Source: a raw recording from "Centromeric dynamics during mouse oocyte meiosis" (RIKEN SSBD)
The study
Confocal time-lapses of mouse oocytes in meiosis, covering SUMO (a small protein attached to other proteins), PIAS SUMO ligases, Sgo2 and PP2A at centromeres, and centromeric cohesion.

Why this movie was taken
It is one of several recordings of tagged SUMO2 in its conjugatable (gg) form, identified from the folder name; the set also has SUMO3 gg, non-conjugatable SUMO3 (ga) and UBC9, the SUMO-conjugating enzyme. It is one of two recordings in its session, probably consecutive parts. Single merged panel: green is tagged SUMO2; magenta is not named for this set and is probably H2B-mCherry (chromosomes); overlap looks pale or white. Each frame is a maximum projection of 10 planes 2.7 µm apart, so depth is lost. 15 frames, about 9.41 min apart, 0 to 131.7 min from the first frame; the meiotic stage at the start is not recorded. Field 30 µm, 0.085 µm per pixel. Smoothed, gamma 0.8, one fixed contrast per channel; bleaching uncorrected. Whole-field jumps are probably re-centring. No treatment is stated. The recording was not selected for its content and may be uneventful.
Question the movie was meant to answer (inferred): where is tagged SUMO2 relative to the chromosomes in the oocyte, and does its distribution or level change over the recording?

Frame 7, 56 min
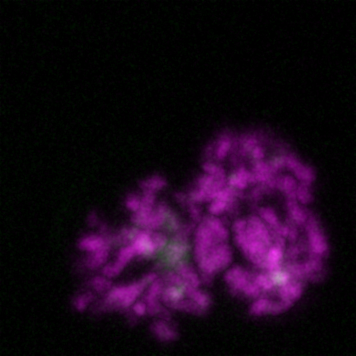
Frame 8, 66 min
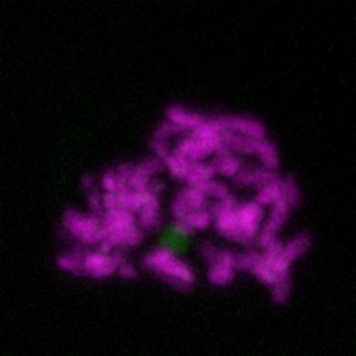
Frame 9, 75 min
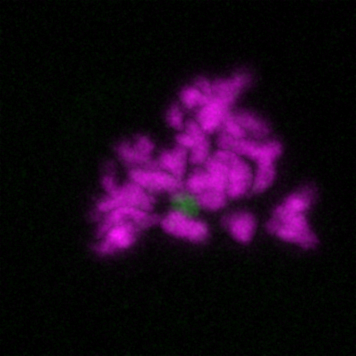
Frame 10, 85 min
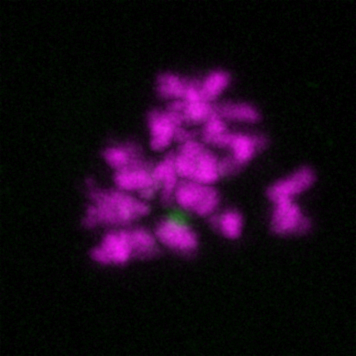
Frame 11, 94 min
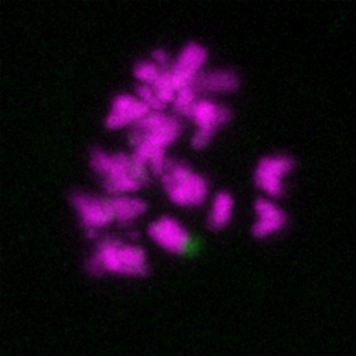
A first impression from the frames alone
A discrete SUMO2 body outlasts the nucleus by about 85 min and shrinks steadily like a slowly dissolving condensate. Seen: nuclear SUMO2 vanishes at 47 min, yet a SUMO2 patch 2.5-3 µm wide remains at 56 min. It becomes round and chromatin-poor, and narrows to about 1 µm by 132 min. Its peak is not lower at 103 min than at 94 min while its width falls, so bleaching alone does not explain the shrinkage; only the last drop is clearly a dimming. Inference: a nucleolus-derived or other SUMO-rich assembly that compacts while losing material or being deconjugated. Allowing for the shift of the whole chromatin group, the 56 min patch lies about where the centre of the perinucleolar ring should be, which supports nucleolar descent. The handover itself fell between frames. True PML bodies are unlikely because mouse oocytes lack them. Tag overexpression could enlarge or create the body.

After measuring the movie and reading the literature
A shrinking SUMO body outlives the oocyte nucleus
In four of five mouse oocytes making tagged SUMO2 or SUMO3, one round SUMO-rich body is seen among the chromosomes within about 20 minutes of nuclear breakdown and narrows from roughly 1.6-2.9 to 0.6-1.0 micrometre (apparent width in projection) over 75-94 minutes; what it is made of and where it comes from were not tested.

No test of identity was possible: there is no nucleolar marker, no endogenous SUMO staining, no usable tag control and no frame that catches the handover. What follows is an observation with a candidate origin.

When the nucleus of this oocyte breaks down, between 38 and 47 minutes, the nucleoplasmic SUMO2 signal collapses, probably by dilution into the cytoplasm. A SUMO-positive disk of 9-10 µm remains inside the chromatin ring at 47 minutes, so the first reader's statement that nuclear SUMO2 vanishes needs correcting. At 56 minutes a patch 2.65 µm wide is present; it narrows in every later frame, to 0.91 µm at 132 minutes, with no trend in peak brightness. From 103 minutes it lies about 3 µm from the nearest chromatin.

The narrowing body is seen in 4 of 5 oocytes that cover breakdown with conjugatable SUMO: three with SUMO2 and one with SUMO3. The fall is steady but has small reversals in the other three. Clear departure from the chromosomes is seen in 2 of 4. Maximum projection of planes 2.7 µm apart could distort any one width or peak, the first fits may include green chromatin, and the last widths are near the resolution limit. A sustained fall in four cells, with chromosomes no blurrier where measured, is unlikely to come from these. Bleaching cannot narrow an object but could explain lost signal.

The fifth oocyte, L25, has no chromatin ring. Its SUMO-positive disk is gone one frame later and no compact body was detected. This fits an origin in the ringed nucleolus or karyosphere, but it is one negative cell, partly out of field for three frames, and a faint body over chromatin could be missed. It also cuts the other way: nucleolar SUMO alone does not suffice. Other green-only bodies before breakdown are a real rival source, although L24 shows no obvious one.

Slow dissolution is only one reading. In L24 the peak rises as the body narrows (rho 0.75), so compaction contributes; in the others the peak has no trend, compatible with loss of material. Complete disappearance was not seen. Deconjugation and liquid behaviour are untested.

The source paper was not accessible, and its Fig. S1C may show the body. The nearest paper opened, PMC9194678, puts SUMO in the oocyte nucleolus before breakdown and around chromosomes later; the passages read do not describe this body. An older SUMO paper could not be opened. The decisive experiment is live imaging of SUMO with a nucleolar marker at one-minute intervals in ringed and unringed oocytes, with endogenous SUMO2/3 staining in uninjected cells.

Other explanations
1. Another pre-existing nuclear body carried over, about 25%. For: green-only bodies lie near the nucleolus in main frames 1-5, L22 frames 1-4 and L12 frames 1-2, and a round green body overlies the nucleolus in L22 frames 3-5. Against: most fade before breakdown, and L24 has no obvious one but the brightest later body.
2. New assembly at or after breakdown (aggregate, spindle- or MTOC-associated condensate, SUMO shed from pericentromeric spots), about 17%. For: several spots brighter than or as bright as the body in the first frames after breakdown, and no frame links it to an earlier structure. Against: one body persists in each cell.
3. Overexpression aggregate as sole cause, about 10%. For: exogenous tagged protein, no control at this stage. Against: L25 expresses the same construct and has none detected; expression levels cannot be compared because contrast is set per movie.
4. Projection, focus, bleaching or display artefact as sole cause, about 3%. Planes are 2.7 µm apart, so single-frame peaks and widths can be sampling effects, but a sustained fall in four cells with chromatin no blurrier (main and L24) is not expected from that.
5. PML body: not tested; PMC9194678 reports none in mouse oocytes.

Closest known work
Nearest opened: PMC9194678 (passages). Same: SUMO with PML clients in the nucleolus and pericentromeric heterochromatin of maturing mouse oocytes, and SUMO around chromosomes after resumption. Left as new: a single body that persists and narrows after breakdown, followed live in 4 of 5 oocytes; the passages read describe none.
PMC4616058 (passages): the SUMO2/3 protease SENP3 is outside the nucleolus in GV oocytes, around chromosomes after breakdown; no such body in the passages read.
PMC8082495 (passages): live fibrillarin-GFP separates SN from NSN oocytes; no tracking through breakdown in the passages read.
PMC11503394 (abstract only): nucleolus to karyosphere.
PMC3322456 (SUMO pathway in oocyte maturation): could not be opened, so prior report remains possible.

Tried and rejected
Saturation: none after breakdown in the main movie. Single-cell oddity: rejected, 4 of 5 conjugatable-SUMO oocytes. Bleaching as cause of narrowing: rejected; as cause of signal loss: not excluded. Focus drift: chromatin does not blur. Conserved compaction of the whole disk into the body: not supported. Chromatin-poor as a general trait: not shown; L24, L12 and late L22 overlap chromatin in projection. L25 negative: the strongest DoG peaks after frame 8 are 12-22 and lie on chromatin, against 24-110 for the persisting bodies in the main movie, L22 and L24 from frame 8. A faint body on chromatin is not excluded, as L12's amplitude dropped to 26 at its second frame and chromosomes in L25 are cut by the field edge in frames 10-12. SUMO3ga: too late. UBC9: not opened. Disappearance: not established; L12's body is near the field edge and absent in frame 15.

